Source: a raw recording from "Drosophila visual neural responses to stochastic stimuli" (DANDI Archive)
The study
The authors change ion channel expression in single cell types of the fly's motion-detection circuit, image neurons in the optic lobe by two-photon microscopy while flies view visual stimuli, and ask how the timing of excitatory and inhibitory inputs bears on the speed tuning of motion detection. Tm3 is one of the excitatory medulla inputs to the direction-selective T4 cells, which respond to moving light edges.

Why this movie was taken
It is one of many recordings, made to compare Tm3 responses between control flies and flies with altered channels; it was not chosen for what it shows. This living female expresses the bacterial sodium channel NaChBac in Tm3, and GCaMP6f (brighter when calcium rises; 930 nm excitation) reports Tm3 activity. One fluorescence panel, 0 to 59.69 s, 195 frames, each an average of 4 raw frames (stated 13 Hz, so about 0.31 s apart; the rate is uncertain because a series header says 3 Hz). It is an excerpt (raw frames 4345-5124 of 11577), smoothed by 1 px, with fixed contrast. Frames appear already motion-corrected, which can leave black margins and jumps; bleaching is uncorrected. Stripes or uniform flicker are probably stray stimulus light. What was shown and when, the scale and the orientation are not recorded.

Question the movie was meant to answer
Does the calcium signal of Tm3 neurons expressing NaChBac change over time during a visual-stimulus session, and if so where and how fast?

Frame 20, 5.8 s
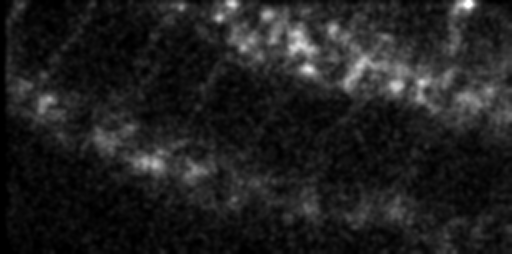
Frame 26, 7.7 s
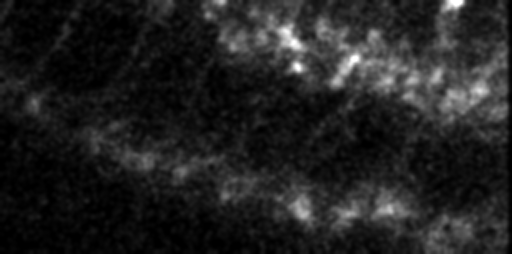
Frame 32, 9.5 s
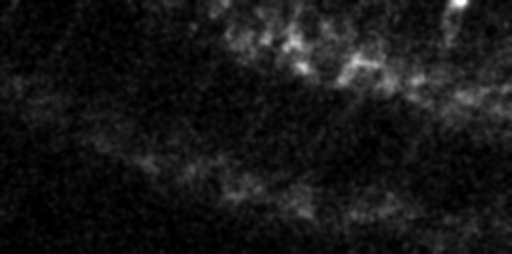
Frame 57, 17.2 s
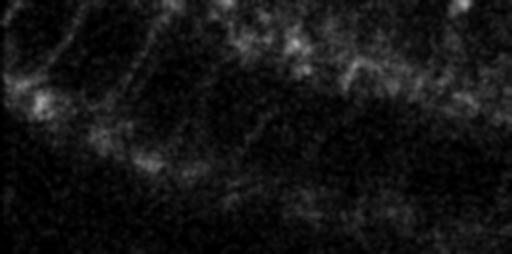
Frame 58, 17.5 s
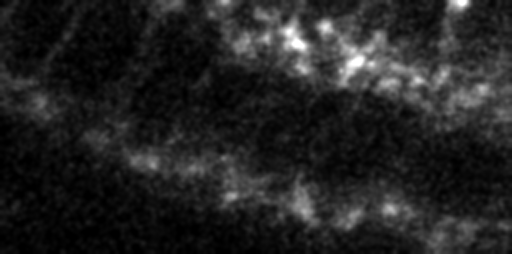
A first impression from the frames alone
Under the 10 s cycle the details may repeat about every 30 s, as if three different epochs or a frozen stimulus sequence recur. Seen: the fine structure that looked irregular often has a partner about 30 s later. Brighter-layer rises at 14.5 and 44.6 s match, as do dips just before a burst at 16.9-17.2 and 47.1-47.4 s, single-frame bursts at 17.5 and 47.7 s, deep dips at 24.9 and 54.8 s, and raised phases ending in a fall at 5.8-6.8 and 36.3-37.2 s. Partners only 10 s apart match less well. The match is imperfect: the map-wide rise at 55.7 s has no comparable event near 25.5 s. Inference: a repeating sequence would turn apparent noise into trial-to-trial reproducibility, and the unmatched rises would be candidates for internal events, perhaps helped by NaChBac. The notes did not consider this. Only one repeat is in view, and it was noticed after the fact.

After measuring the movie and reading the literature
Possible 30-second repeat beneath a ten-second response cycle
In one fly, neurons answering a roughly ten-second cycle responded more alike every third cycle, but only two of three such pairs matched, mostly in the late burst, and neither of two other flies with the same cycle clearly showed it, so one minute cannot tell a repeating stimulus from chance.

The tests that would decide this could not be run: there is no stimulus log, only 780 of 11577 raw frames are in view, and the source paper could not be opened. What follows rests on six cycles from one fly.

Tm3 neurons carry brightening signals to the T4 motion detectors. Here both arbor layers brighten and dim every 10 s. Folding at 10.05 s explains 69% of the variance, and 92% and 81% in a control and a slowpoke fly. The same period in three genotypes points to the stimulus, which is inference.

The question is whether the irregularities on that cycle recur every third cycle. Two of three pairs do. With the mean cycle removed, cycles 30 s apart correlate at +0.38 and every other separation is negative. The coincidences the reader listed are mostly in the pixels, including the bursts at 17.5 and 47.7 s and the dips before them. The third pair, cycles 3 and 6, correlates at only 0.05 to 0.17 by region. The likeness lies mostly in the late burst; in the raised phase, where most of the irregular detail sits, it is weak, and nil in the lower-left layer. A lag scan of the lower-left residual peaks at 44.9 s, not 30 s.

Could chance do this? The best possible pairing p is 1/15. In simulated cycles that vary independently, 2.8% reach this value at 30 s and 4.3% at any of three lags. That favours a true repeat, though the simulation rests on my guess at the variability and the pattern was noticed after the fact. Against a repeat, neither testable fly clearly shows one (-0.13 and -0.25), although the control has little left to correlate, and a third fly without a stable cycle has its highest, weak residual at 30 s (0.07).

Could processing do it? The image slips 5 to 11 px at each burst, probably a registration error; re-aligning keeps the result. Averaging four raw frames makes three cycles fall on almost whole frames, which favours 30 s, but in simulation adds only 0.03 to 0.06 to the high-passed correlation with realistic noise. The one-minute excerpt is the real limit.

I put chance ordering at 48% and a repeating 30 s or three-epoch stimulus at 42%, so I cannot tell. Either is ordinary: 10 s epochs and stochastic stimuli are common practice. The idea that the 55.7 s rise is internal, or helped by NaChBac, rests on one event and is untested.

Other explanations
(a) Sequence of three epochs, or a 30 s frozen stochastic sequence (about 42%). For: the 30 s excess, the burst match in cycles 2 and 5, mismatch at 10 s, simulation. Against: pair 3-6 fails, no raised-phase repeat in lower-left, not clear in two other flies. Needs the log or the full recording.
(b) Pseudo-random epochs in which some types recur at 30 s by order alone (about 6%). For: two pairs match and one does not. Not separable here.
(c) Registration, sampling or stray light (about 4%). Shifts are locked to the cycle, but correcting them keeps the result and the background has no 30 s peak. Averaging four frames gives 32.66 frames a cycle, so three cycles fall almost on whole frames and can favour 30 s. Simulated identical cycles gain only 0.03-0.06 in high-passed correlation with realistic noise, against about 0.16 over the next lag in the data, and reach a residual of 0.38 in 0.25% of runs; without noise 17% do, but with residual variance of 1% against about 30% here.
(d) The 55.7 s rise as an internal or NaChBac event (side claim): one real event, unmatched only if the sequence is assumed; no test possible.

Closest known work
Nearest opened: PMC13211874 (passages read): full-field ON and OFF flashes of 5 s each, a 10 s epoch, in C2/C3, T4/T5 or Mi1, and pseudo-randomised stimuli. Same: a 10 s epoch is ordinary practice. Differs: other lab and cells; no 30 s sequence seen in the passages read. PMC6823504 (passages read): fly Mi1 imaged at about 13 Hz during a stochastic binary full-field stimulus for about 10 min. Same: stochastic stimulus, a T4 input, frame rate. Differs: voltage or glutamate, no 10 s cycle or repeat in the passages read. PMC7515906 (passages read): repeated and randomised flashes in medulla neurons, averaged over repeats. PMC12487611 (abstract only): NaChBac lowers excitability in Kenyon cells, a caution against assuming it adds events. Left as new: nothing established; only an untested weak 30 s likeness in one recording.

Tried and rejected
Pixel-block residuals for extra map detail at 30 s: little beyond the shared signal (-0.12). Cross-fly matching for a common sequence: best high-passed correlation with main 0.46 (control, lag -27.7 s) and 0.37 (slo 3075), maxima over 197 lags with sd 0.15; not taken as evidence. The 30 s excess depends on the fold period: upper 0.08 at 9.9 s, 0.31 at 10.03 s; lower-right -0.14 at 9.9 s, 0.23 at 10.03 s. Smoothing by 1 to 3 frames keeps 30 s positive (upper 0.36-0.39, lower-left 0.45-0.53, lower-right 0.30-0.41), but pair 3-6 stays near zero in the upper layer (0.03-0.06) and rises to 0.49 in lower-left. Checks failed on script errors and were rerun.

